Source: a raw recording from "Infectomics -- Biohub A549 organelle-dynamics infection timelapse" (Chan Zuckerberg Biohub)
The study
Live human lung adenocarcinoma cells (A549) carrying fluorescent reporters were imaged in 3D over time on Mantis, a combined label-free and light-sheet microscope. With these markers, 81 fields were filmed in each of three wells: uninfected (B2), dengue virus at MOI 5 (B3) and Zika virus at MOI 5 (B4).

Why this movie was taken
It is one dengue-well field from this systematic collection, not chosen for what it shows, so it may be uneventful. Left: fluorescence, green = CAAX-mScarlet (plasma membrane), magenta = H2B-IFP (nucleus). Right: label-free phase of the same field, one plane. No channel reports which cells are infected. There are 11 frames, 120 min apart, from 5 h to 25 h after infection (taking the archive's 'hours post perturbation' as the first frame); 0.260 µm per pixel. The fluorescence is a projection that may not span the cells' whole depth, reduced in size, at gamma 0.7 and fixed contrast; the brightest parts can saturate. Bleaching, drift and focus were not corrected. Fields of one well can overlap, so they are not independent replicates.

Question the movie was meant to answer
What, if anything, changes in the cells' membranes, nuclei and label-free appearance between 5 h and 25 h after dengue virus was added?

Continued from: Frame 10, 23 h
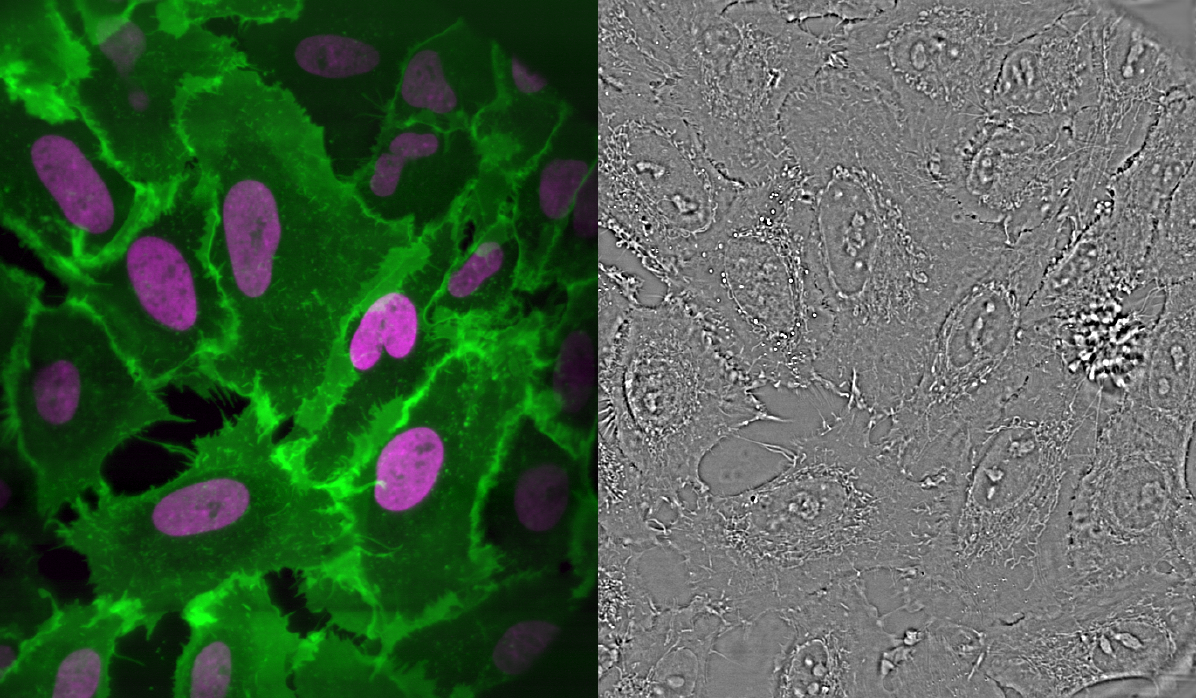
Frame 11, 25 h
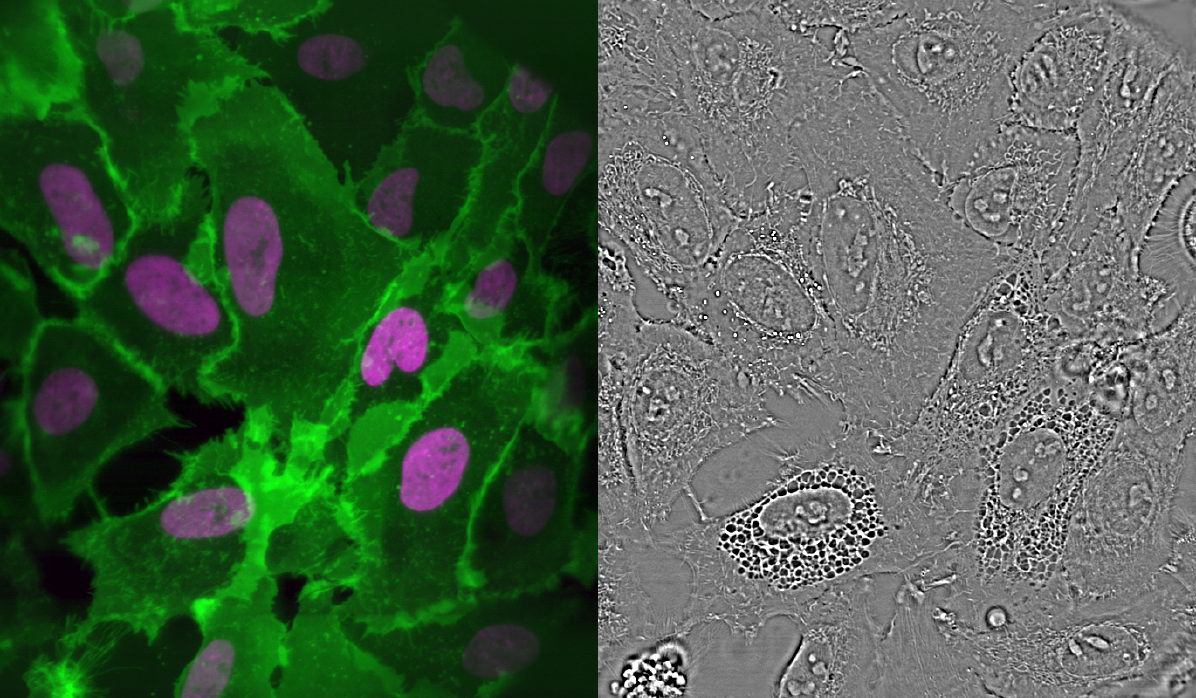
Three neighbouring cells have filled with vacuoles within two hours, the first abrupt organelle change in this field. In phase, a honeycomb of rounded compartments, about 1–2 µm across, surrounds the nucleus of the formerly elongated cell and spreads through its right-hand neighbour and the notched-nucleus cell; at 23 h all three were only granular. The compartments look optically thinner than cytoplasm, unlike the bright puncta around the left cell's nucleus, and lack clear CAAX rims. Swollen ER or endolysosomes thus fit better than lipid droplets, although focus can invert this contrast. The nuclei stay intact and the cells spread, so this is not classical apoptosis. Three uninfected fields and one Zika field show no such honeycomb at 25 h. Zika can cause ER-derived vacuoles in other work (PMC6971992), so late dengue infection is plausible, but local stress could do the same.

One daughter of the 15–17 h division has become a blebbed, refractile ball with radiating CAAX fibres and no visible H2B, a second candidate death; re-entering mitosis about 8 h after division is unlikely. The earlier right-hand ball, lying against two of the vacuolated cells, has shrunk without producing daughters, strengthening death there. At the right edge another cell has rounded on retraction fibres, perhaps entering mitosis. The bilobed daughter nucleus has become a single bean shape.

Without an infection marker, the link to dengue remains suggestive.

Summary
A549 cells form an epithelial sheet in which crawling, contact, division and survival continually reshape coverage. From 5 to 13 h, ruffles and fringed edges advanced, then often disappeared at contacts. The elongated cell first moved away from an adhesive end, then back toward it by 11 h, and spread broadly by 13–15 h. Bare substrate fell from about a quarter of the field at 5 h to about an eighth at 17 h, then gaps reopened locally, so contacts stayed dynamic.

Three divisions are supported: one cell rounded at 15 h and had two daughters by 17 h; another divided between 17 and 19 h; a third showed condensed chromosomes at 21 h and two daughters at 23 h. The notched nucleus kept its cleft while its cell moved and changed shape.

One cell probably began dying by 23 h. A second candidate death, by 25 h, was a daughter of the first division. At 25 h, three neighbouring cells had become packed with vacuoles, yet kept intact nuclei and spread bodies. The vacuoles' identity and cause are unknown.

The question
The movie answers what changed partly, and whether dengue caused it not at all. Membranes remodelled throughout, but ruffling, retraction and overlap (5–21 h) look like ordinary A549 motility and also occur in three uninfected fields. Nuclei changed shape and divided (15–17, 17–19 and 21–23 h); uninfected fields show divisions and lobed nuclei too. H2B dimmed by about 57% over the movie, against 44–51% in those uninfected fields, so most of the dimming is probably bleaching. The label-free appearance changed most: the three cells were granular through 23 h and vacuolated at 25 h. No such honeycomb appears in the three uninfected fields or one Zika field at 25 h, which makes it the best candidate for a dengue effect. It is still one cluster in one part of one well. Refractile, blebbed bodies also appear in uninfected fields, so the two candidate deaths (23 and 25 h) are weaker evidence. Infection is unmarked throughout.

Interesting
1. Three neighbouring cells vacuolated within one interval, and two of them touch the cell that probably died at 23 h. Shared infection, local spread, common lineage or signals from the dying cell could explain the clustering. I am confident of the vacuoles, which an overlapping field also shows, and unsure of their origin; their low optical density favours fluid-filled ER or endolysosomes over lipid droplets. Faster imaging with ER, LAMP1 and lipid-droplet markers, followed by NS3 or dsRNA staining, would distinguish these; more fields per well would give the background rate.

2. The notched nucleus kept its cleft for 20 h despite large changes in cell shape. In the third division, a lobed mother nucleus gave one daughter with a bilobed nucleus at 23 h, which was a single bean shape by 25 h. Lobulation can therefore be stable in one cell and pass within two hours in another; lamina composition or cytoskeletal squeezing may decide which. The shapes are clear; the mechanism is a guess. Lamin A/C and tubulin imaging, lineage tracking and microtubule disruption could test it.

3. Rounded cells at 15 and 21 h kept retraction fibres, and daughters soon covered the cleared ground. In other cultured cells, daughters respread along such fibres into the mother's footprint (PMC7614879). I am moderately sure the same happens here, because two-hour gaps hide the process. Minute-scale imaging, integrin markers and laser cutting of fibres could test it.

